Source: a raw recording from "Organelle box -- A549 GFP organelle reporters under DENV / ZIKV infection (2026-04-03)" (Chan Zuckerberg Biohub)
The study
Live A549 human lung adenocarcinoma cells, each well carrying one GFP-tagged organelle marker, were imaged in 3D every 6 h on a spinning-disk confocal under Dengue virus, Zika virus or uninfected conditions (two control wells).

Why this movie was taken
It is one of 9 fields of the Dengue-infected well C3, part of a collection made to follow organelle reporters and cell morphology with and without infection; it was not chosen for what it shows. Left panel: GFP-tagged PNPLA2, a marker for lipid droplets, as a maximum projection that may not span the whole cell depth (gamma 0.7, fixed contrast; brightest parts can saturate). Right panel: label-free phase of the same field, one plane, reconstructed from brightfield. No channel reports which cells are infected. Scale 0.352 µm per pixel. Only 4 frames, 0, 6, 12 and 18 h after the first; filming began a few hours after virus was added, exact delay and dose not given. Cells can move, divide or detach unseen between frames. Bleaching, drift and focus are uncorrected. Companion movies show Zika-infected (D3) and uninfected (A3, B3) wells; fields of one well may overlap and are not independent replicates.

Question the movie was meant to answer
In a Dengue-exposed well, do the PNPLA2 signal's level and distribution, and the cells' number and shape, change over 18 h, and does any change differ from uninfected wells?

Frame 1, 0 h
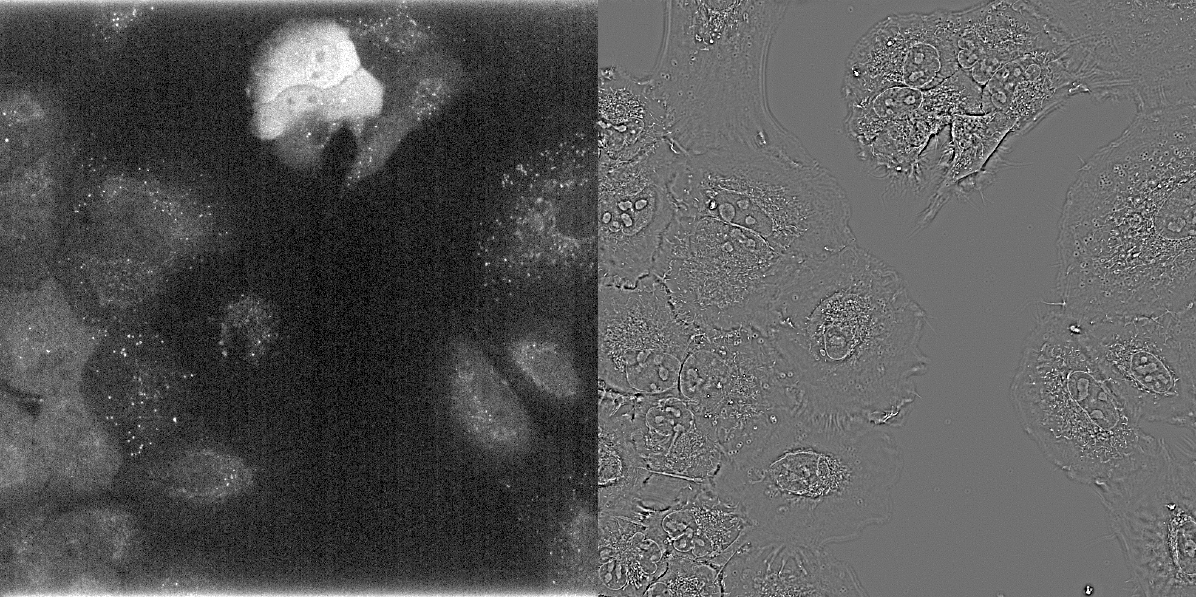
These A549 lung epithelial cells store fatty acids as triglyceride in lipid droplets. PNPLA2 (ATGL), the tagged protein, is the lipase that docks on the droplet surface and makes the first cut, releasing fatty acids for mitochondrial oxidation or membrane synthesis; in other work its activator is ABHD5 and its inhibitor G0S2. Dengue replicates on remodelled ER membranes, its capsid protein binds droplets, and in other cells infection drives droplet breakdown by lipophagy. The experiment therefore asks whether the lipase's level or placement shifts as infection could advance.

At this first time point, a few hours after virus addition, the cells look healthy: they are flat and well spread, with broad thin lamellae, distinct nucleoli and granular perinuclear cytoplasm, and they form patches around open substrate. In many cells PNPLA2 marks scattered perinuclear puncta, probably small droplets, over a dim diffuse pool. Two adjoining cells in the upper cluster carry far more reporter, spread through cytoplasm and apparently nucleus, sparing what look like nucleoli. Probably they express more tagged protein than their droplets can bind, or free GFP has been cleaved off; near-saturation could also hide puncta. Such cell-to-cell variation this early need not reflect infection, which nothing here reports.

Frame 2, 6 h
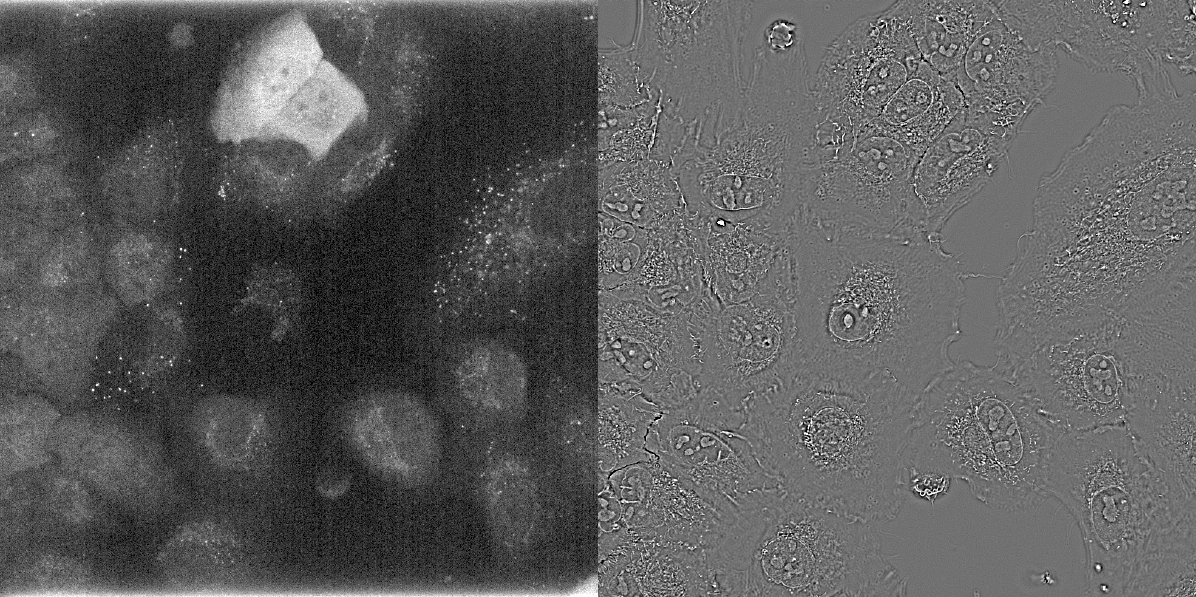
The A549 cells are still motile and spreading rather than showing widespread damage. Cells around the gap extended lamellae and narrowed the open substrate, the upper cluster filled its notched lower edge, and the large cell on the gap's far side elongated. Actin-driven protrusion probably powers this, as in uninfected epithelial cells; the uninfected wells close their gaps over the same hours.

The two high-expressing cells kept their diffuse PNPLA2 but became more angular and about a tenth dimmer per unit area. Their footprint grew by nearly a fifth and their summed signal did not fall, so flattening alone could account for the dimming, although near-saturation at the start blurs the comparison. Across the field the number of detectable puncta barely changed. The clear exception is the central cell, which lost its discrete puncta and retains a hazy perinuclear crescent; the left patch thinned only modestly, while the large elongated cell still carries many. In the central cell droplets may be shrinking through lipolysis or lipophagy, or PNPLA2 may be leaving them, but a focus shift could give the same result.

Two small, compact granular bodies with faint reporter signal have appeared, probably dying cells or remnants. Similar bodies occur in the uninfected wells, so neither they nor the patchy puncta loss can be assigned to Dengue.

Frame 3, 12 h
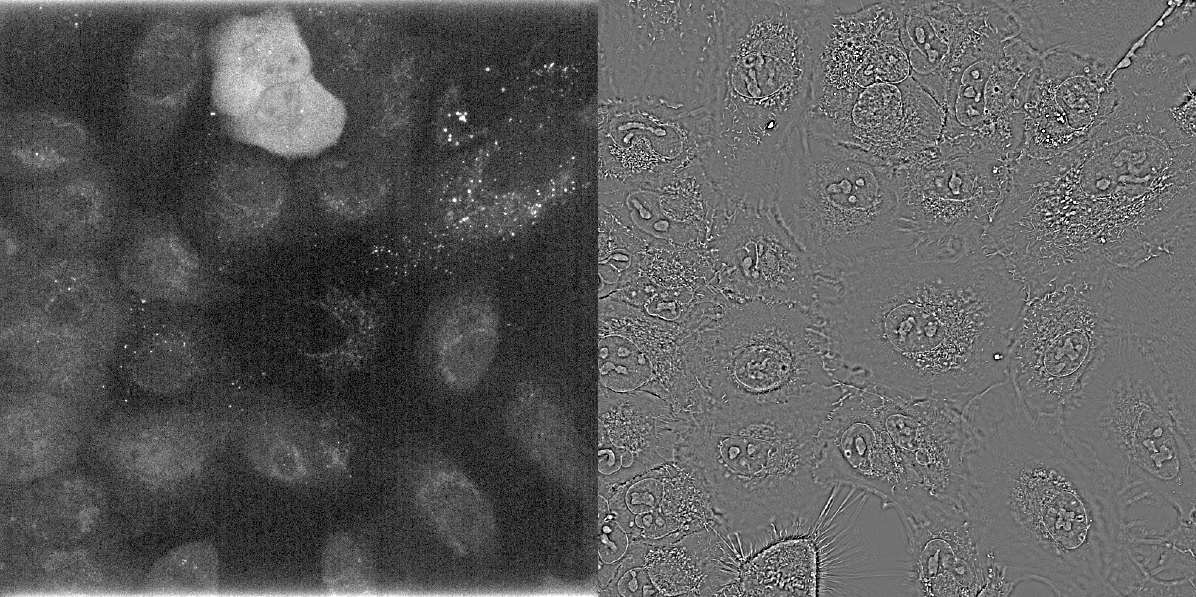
The A549 cells have spread out of their patches into a more even, nearly continuous layer. The large open gap is mostly closed, and cells below the high-expressing pair now sit farther apart. Migration with loosened contacts probably explains this; division between frames may contribute. At the lower border, one dense, sharply edged cell bristles with straight retraction fibres, meaning it has pulled in from a wider footprint, either to round up for mitosis or to withdraw under stress. Uninfected wells contain such cells too.

The droplet pattern has become more uneven. Detectable PNPLA2 puncta in the left patch fell by about half since 6 h, while cells on the far side of the former gap kept as many or more. There the formerly elongated cell is more compact and keeps many, and a neighbour holds a tight cluster of larger, brighter ones lying over refractile granules, consistent with droplet growth or clustering, or more lipase per droplet. The probable central cell shows fine granules and threads around its nucleus, perhaps ER-associated reporter, so its earlier puncta loss was not clearly progressive.

The high-expressing pair remains diffuse, dimmer and rounder in outline. The lower cell's nucleus is now larger, round and mottled, with indistinct nucleoli in phase; it may be preparing to divide, though one focal plane cannot establish that. The two compact bodies are gone, probably detached. Nothing here is specific to Dengue.

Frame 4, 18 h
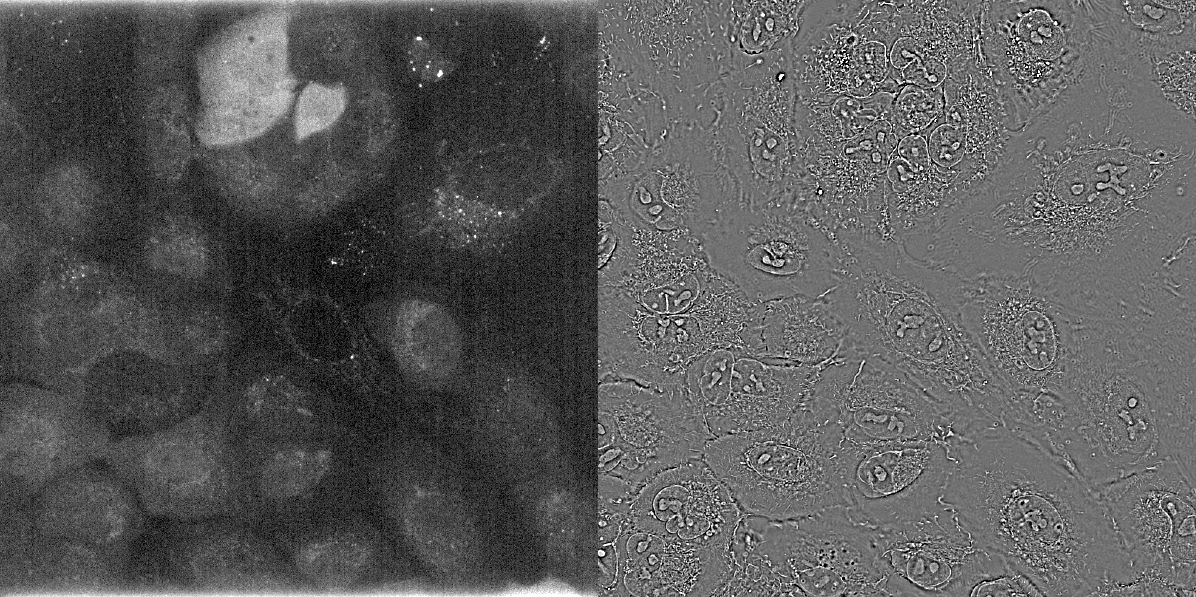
The A549 cells are still repacking rather than dying en masse, and the high-expressing group has probably gained a cell by division. Dimmer neighbours now crowd around it in a compact rosette of closely spaced nuclei. The bright cytoplasm forms one broad region and a small wedge with a dark gap between them. The broad region contains two nuclei separated by a cell border, each with PNPLA2 reporter excluded from its nucleoli, and the wedge is almost filled by a third nucleus. Two bright nuclei have therefore become three. The lower cell, whose nucleus was enlarged and mottled at 12 h, probably divided between frames into the lower part of the broad region and the wedge; a bright cell arriving from outside the field is less likely. The wedge daughter may be poorly spread or squeezed by its neighbours. Diffuse PNPLA2 still stops at sharp borders with the dim cells, which argues against fusion with them.

The retraction-fibre cell is no longer recognisable; it may have re-spread, divided or detached. Detectable puncta fell by about a third or more across the field, the steepest drop so far. The large puncta-rich cell has spread and its fewer PNPLA2 puncta still lie mainly on one side of the nucleus. Lipolysis, dimming of the reporter or a focus shift could explain this. Its neighbour keeps large bright puncta, while the elongated central cell retains only a thin perinuclear network.

Over 18 h droplet changes differ from cell to cell, without widespread cytopathic damage. Uninfected wells also lose puncta over this period, so the loss is not by itself a sign of Dengue.

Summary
A549 cells store fatty acids in lipid droplets, and PNPLA2 on the droplet surface starts their release for oxidation or membrane synthesis. In liver-derived and other cells, Dengue draws on this store through lipophagy and replicates on ER membranes (PMC3185800). At 0 h the cells lay in patches around open substrate; many carried PNPLA2 puncta, while two adjoining cells were filled with diffuse reporter. By 6 h lamellae had narrowed the gap, one central cell had lost its discrete puncta, and two compact bodies, probably dying cells or remnants, had appeared. By 12 h the layer was nearly continuous, one cell had retracted onto straight fibres, and puncta had thinned in the left patch but not on the far side of the former gap. By 18 h puncta had fallen across the field, a tight rosette surrounded the high-expressing cells, and these had become three, probably by division of one of the pair. Visible nuclei rose from roughly 25 to 35, so proliferation probably added to migration in closing the layer, although no mitotic figure was captured.

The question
Within this field, detectable PNPLA2 puncta changed little from 0 to 6 h, then declined through 12 and 18 h to about 40–50% of the start, while a few cells kept large bright ones. The high expressors' diffuse signal fell by about 30%. Cells rearranged and packed more densely, without mass rounding or detachment. Three fields from the two uninfected wells showed similar or larger puncta losses over 18 h than two further Dengue-well fields, also closed their gaps, and contained compact bodies and retracted cells; one uninfected high expressor dimmed at least as much. No Dengue-specific change is therefore apparent, and bleaching, focus or culture conditions common to all wells could explain the shared decline. The comparison is small, fields are not independent, gaps of 6 h leave identities uncertain and infection is unreported, so a modest or infected-cell-only effect is not excluded. Absence of visible damage does not show absence of infection.

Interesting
1. The high expressors hold PNPLA2 diffusely, apparently in the nucleus too, in every frame, and uninfected wells contain similar cells. Excess protein may exceed droplet binding sites, or GFP may be cleaved free. The pattern is clear, its cause uncertain, and infection is not needed to produce it. An anti-GFP blot of sorted bright cells, unsaturated imaging and a neutral-lipid dye would separate these.

2. Large bright puncta persist in one cell at 12 and 18 h, probably the same cell, while others show only fine perinuclear threads. Cells may differ in droplet growth, lipolysis or PNPLA2 placement between droplets and ER. Confidence is moderate for the difference, low for the cause. Neutral-lipid and ER dyes, a human-active ATGL inhibitor such as NG-497 (PMC9011347) and Dengue NS3 or dsRNA staining would test it.

3. Two high-expressing nuclei at 0, 6 and 12 h become three at 18 h, after the lower cell's nucleus had enlarged and turned mottled. Division probably passed the high-expression state to both daughters, one of them a small wedge almost filled by its nucleus. Confidence is good for the third nucleus, moderate for division. Imaging every 10 minutes with membrane, nuclear and caspase reporters, in infected and uninfected wells, would decide and show whether the wedge spreads or is squeezed out.

